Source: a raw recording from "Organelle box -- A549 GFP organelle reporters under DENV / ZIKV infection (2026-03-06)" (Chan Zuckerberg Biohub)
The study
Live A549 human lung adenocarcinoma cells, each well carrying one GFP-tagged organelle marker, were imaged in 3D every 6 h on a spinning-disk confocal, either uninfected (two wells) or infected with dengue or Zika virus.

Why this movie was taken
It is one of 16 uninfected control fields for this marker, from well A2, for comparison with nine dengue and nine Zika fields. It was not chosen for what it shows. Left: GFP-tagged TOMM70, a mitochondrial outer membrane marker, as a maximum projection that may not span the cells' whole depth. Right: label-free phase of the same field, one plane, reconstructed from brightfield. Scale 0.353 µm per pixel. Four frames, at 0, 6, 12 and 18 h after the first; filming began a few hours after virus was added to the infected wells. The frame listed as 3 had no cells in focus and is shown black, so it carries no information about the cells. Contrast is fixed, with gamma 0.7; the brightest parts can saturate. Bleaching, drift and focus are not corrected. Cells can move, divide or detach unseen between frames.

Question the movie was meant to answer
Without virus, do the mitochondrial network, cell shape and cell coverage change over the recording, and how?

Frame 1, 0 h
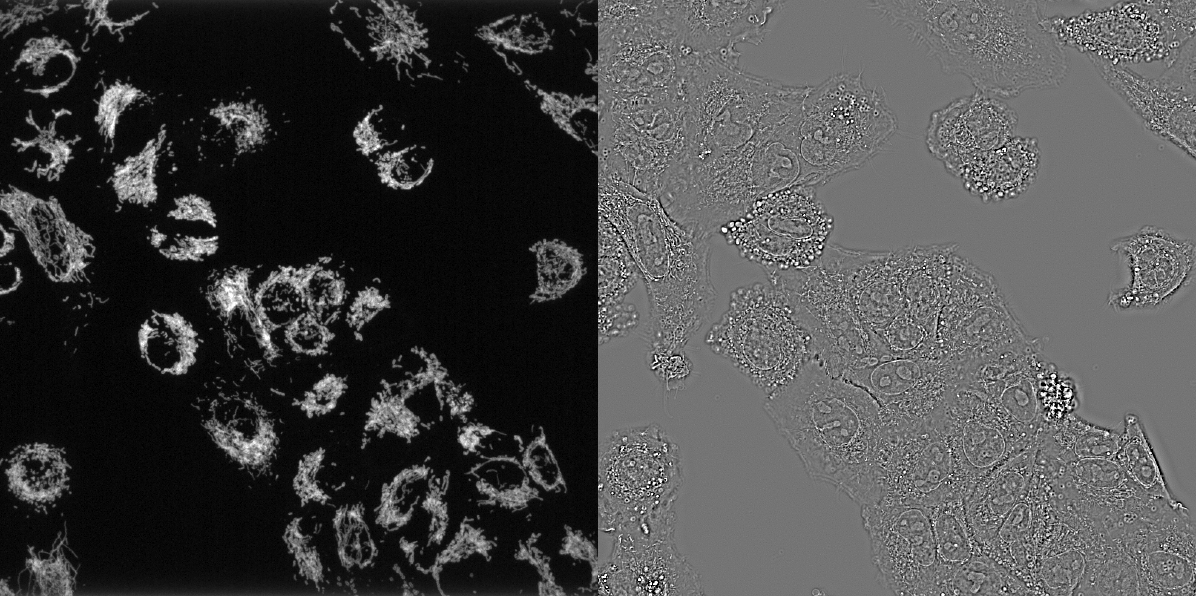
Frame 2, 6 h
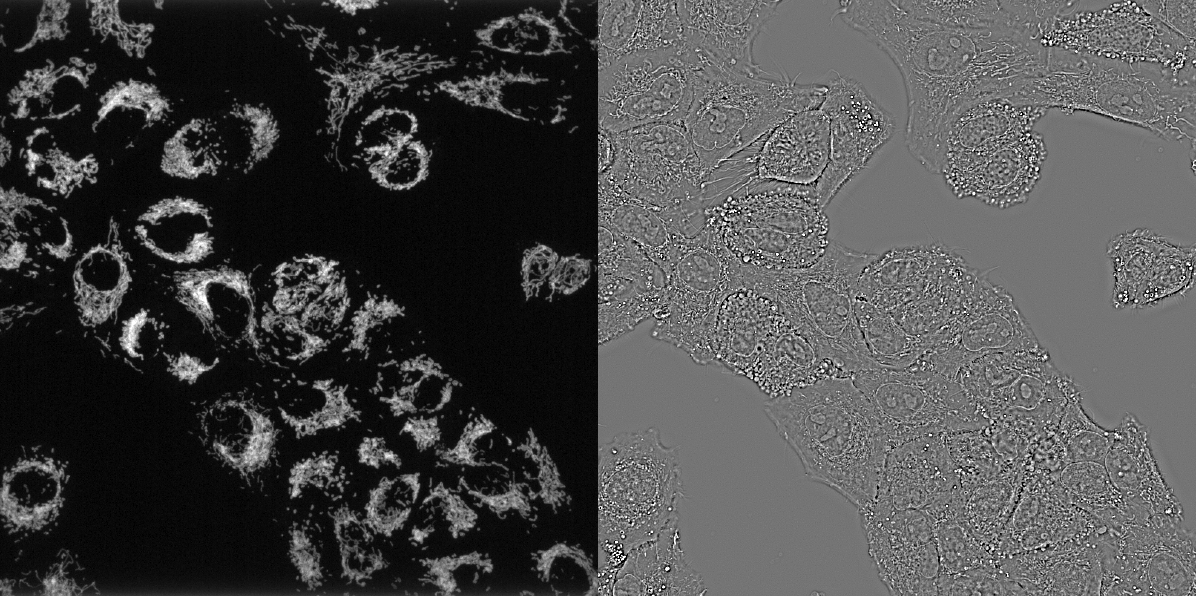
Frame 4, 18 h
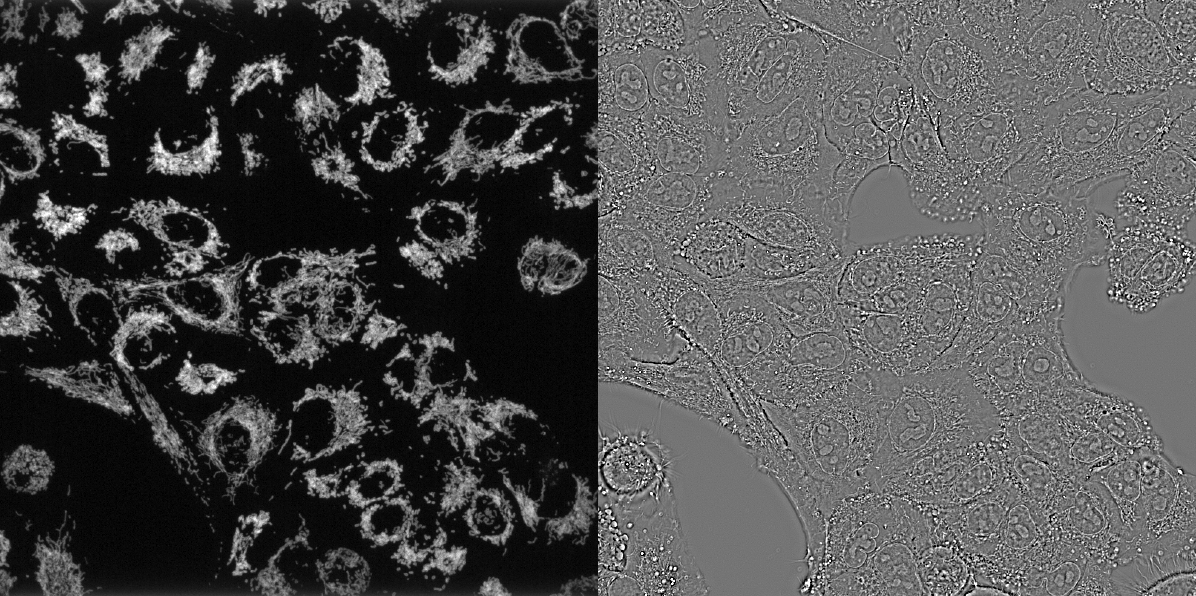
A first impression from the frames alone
A possible multinucleate cell whose separate mitochondrial rings merge into one shared tangle. Seen: at 0 h, three nuclei crowd into one outline, each with its own TOMM70 ring. By 6 h the rings are a coarse tangle. At 18 h the tangle surrounds four nuclei in a larger rounded outline. Inference: if this is one cell from failed cytokinesis or fusion, mitochondria that served separate nuclei have pooled and perhaps fused across a common cytoplasm. A rise from three to four nuclei could mean one nucleus divided without the others, or that one was hidden earlier. Tightly packed cells remain possible, and a bright line between two nuclei at 18 h favours them. In infected fields such a structure could be mistaken for a virus-induced syncytium, so its presence in a control matters.

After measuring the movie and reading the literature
Crowded or many-nucleated cell cluster, left undecided
One compact cluster in an uninfected control holds several nuclei with closely interwoven mitochondria and a clear border reaching only about halfway across it, so this movie cannot decide between packed separate cells and a cell with more than one nucleus.

The tests that would decide this, a membrane or DNA label, the 3D stack, or exchange of a dye or photoactivated GFP, cannot be run on this movie. The tests I could run point both ways.

In one cluster, seen in all three usable frames, several nuclei sit in one granular outline with interwoven TOMM70 mitochondria. About three nuclear outlines are visible at 0 h and four at 18 h, but one may be hidden at 6 h and the 12 h frame is black, so no nuclear division is shown. The claim that rings become one tangle is only partly borne out. At a grey cut of 80 the group goes from one piece to three lobes to one; at 70 it never splits; at 90 it is in pieces at 0 and 6 h and mostly one at 18 h.

For separate cells: at 18 h a sharp line enters from a notch on the left. It is the strongest line in the cluster interior, and across it alone the mitochondria join only at level 53. It stops about halfway. I infer, but have not shown, that it is membrane. Missing lines elsewhere mean little, since an apparent cell border beside the group at 0 h is also invisible.

Against separate cells: across 131 strong phase lines in six movies, mitochondria on the two sides join at a median level of 20, and only 18 of 131 reach 73, several of them not true borders. The cluster's lobes join at 73-90, apart from one pair at 60, whereas its outside neighbours are cut off at 14-25 in four of four tests at 6 and 18 h. At 18 h the contact passes round the end of the line. This went against my first draft, and I lowered packed cells from 80% to about 55%. A bi- or trinucleate cell within the group is about 30%, one cell for all nuclei about 13%. The control is imperfect, because strong lines favour junctions with gaps over overlapping cells.

Maximum projection of stacked cells could by itself produce the tangle. TOMM70 area rose about as much as the field's (1.55- against 1.52-fold), and lobe brightness does not separate the group from neighbours. Touching groups are visible in all five other movies opened, but no multinucleate cell could be established in any.

The nearest paper opened found no significant polynucleated fraction in untreated A549. Spontaneous multinucleation in other tumour lines and mitochondrial mixing after fusion are known. Nothing new is established; the archive's 3D stack and virtual membrane channel are the next check.

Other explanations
1. A bi- or trinucleate cell within the group (for instance two or three of N1, N2 and N3, beside a separate N4): about 30%. For: no line among N1-N3, strong N2-N3 joining (90). Against: missing lines are uninformative in one phase plane; N1-N2 join only at 60; N4 is joined to N3 as strongly as N2 is.
2. One cell holding all nuclei, with a partial cleft or fold: about 13%. For: contact persists round the end of the line, common outer outline, separation from neighbours at 6 and 18 h. Against: strong internal line at 18 h, lobed GFP at 6 h.
3. Cell-cell fusion during the recording: about 2%. No event filmed; lobes were already joined at 85-87 at 0 h.
Projection and display: could by themselves produce the 'tangle' in any of these. A maximum projection superposes stacked cells, the phase is one plane, and the missing 12 h frame hides any division. Saturation is negligible.

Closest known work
Nearest opened: PMC6199859 (passages). Same cell line: untreated A549 form large confluent islands, and a significant polynucleated giant-cell fraction was seen by DAPI with staurosporine but not in untreated cultures. Differs: drug treatment, DNA stain, no mitochondrial movie. It lowers the prior for multinucleation but does not exclude a single cell.
PMC2912852 (passages): PEG-fused HeLa polykaryons, usually 4-6 cells, re-mix respiratory-chain complexes in 10-24 h, using two colours. Same idea of pooled mitochondria; one-colour TOMM70 here cannot test exchange.
PMC2669054 (passages): live video of myxofibrosarcoma lines, almost all multinucleate cells by division without cytokinesis, one apparent fusion.
PMC5923373 (passages): giant cells arising spontaneously in tumour lines.
PMC5624876 (abstract only): entosis in adherent cultures, an untested lead.
Left as new: nothing established; at most one possible example in an untreated TOMM70-GFP A549 control.

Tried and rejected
My first-draft claim that connectivity carries no information: withdrawn, since strong borders usually cut it (median 20). It still cannot prove shared cytoplasm. My first-draft claim that connectivity clearly falls and then rises: narrowed, because it depends on the cut. The hand-picked pairs in a check included both joined (76-84) and poorly joined (47, 16) ones, and one strong-edged right neighbour at 13; the first draft left out the last two. The 106 joining with the left neighbour at 0 h is weak evidence, since their border scores within the null (46) and that they are separate is inferred. Lobe brightness as an identity tag: overlaps neighbours. Full-length 18 h line and 6 h inner seam: not above null. Some strong lines in a check are granules or nuclear edges, and strong lines favour steep junctions with gaps, so this control is biased against overlapping cells. Condition comparison: not attempted, one field per virus. Nuclear counts and group sightings are by eye and not blind.

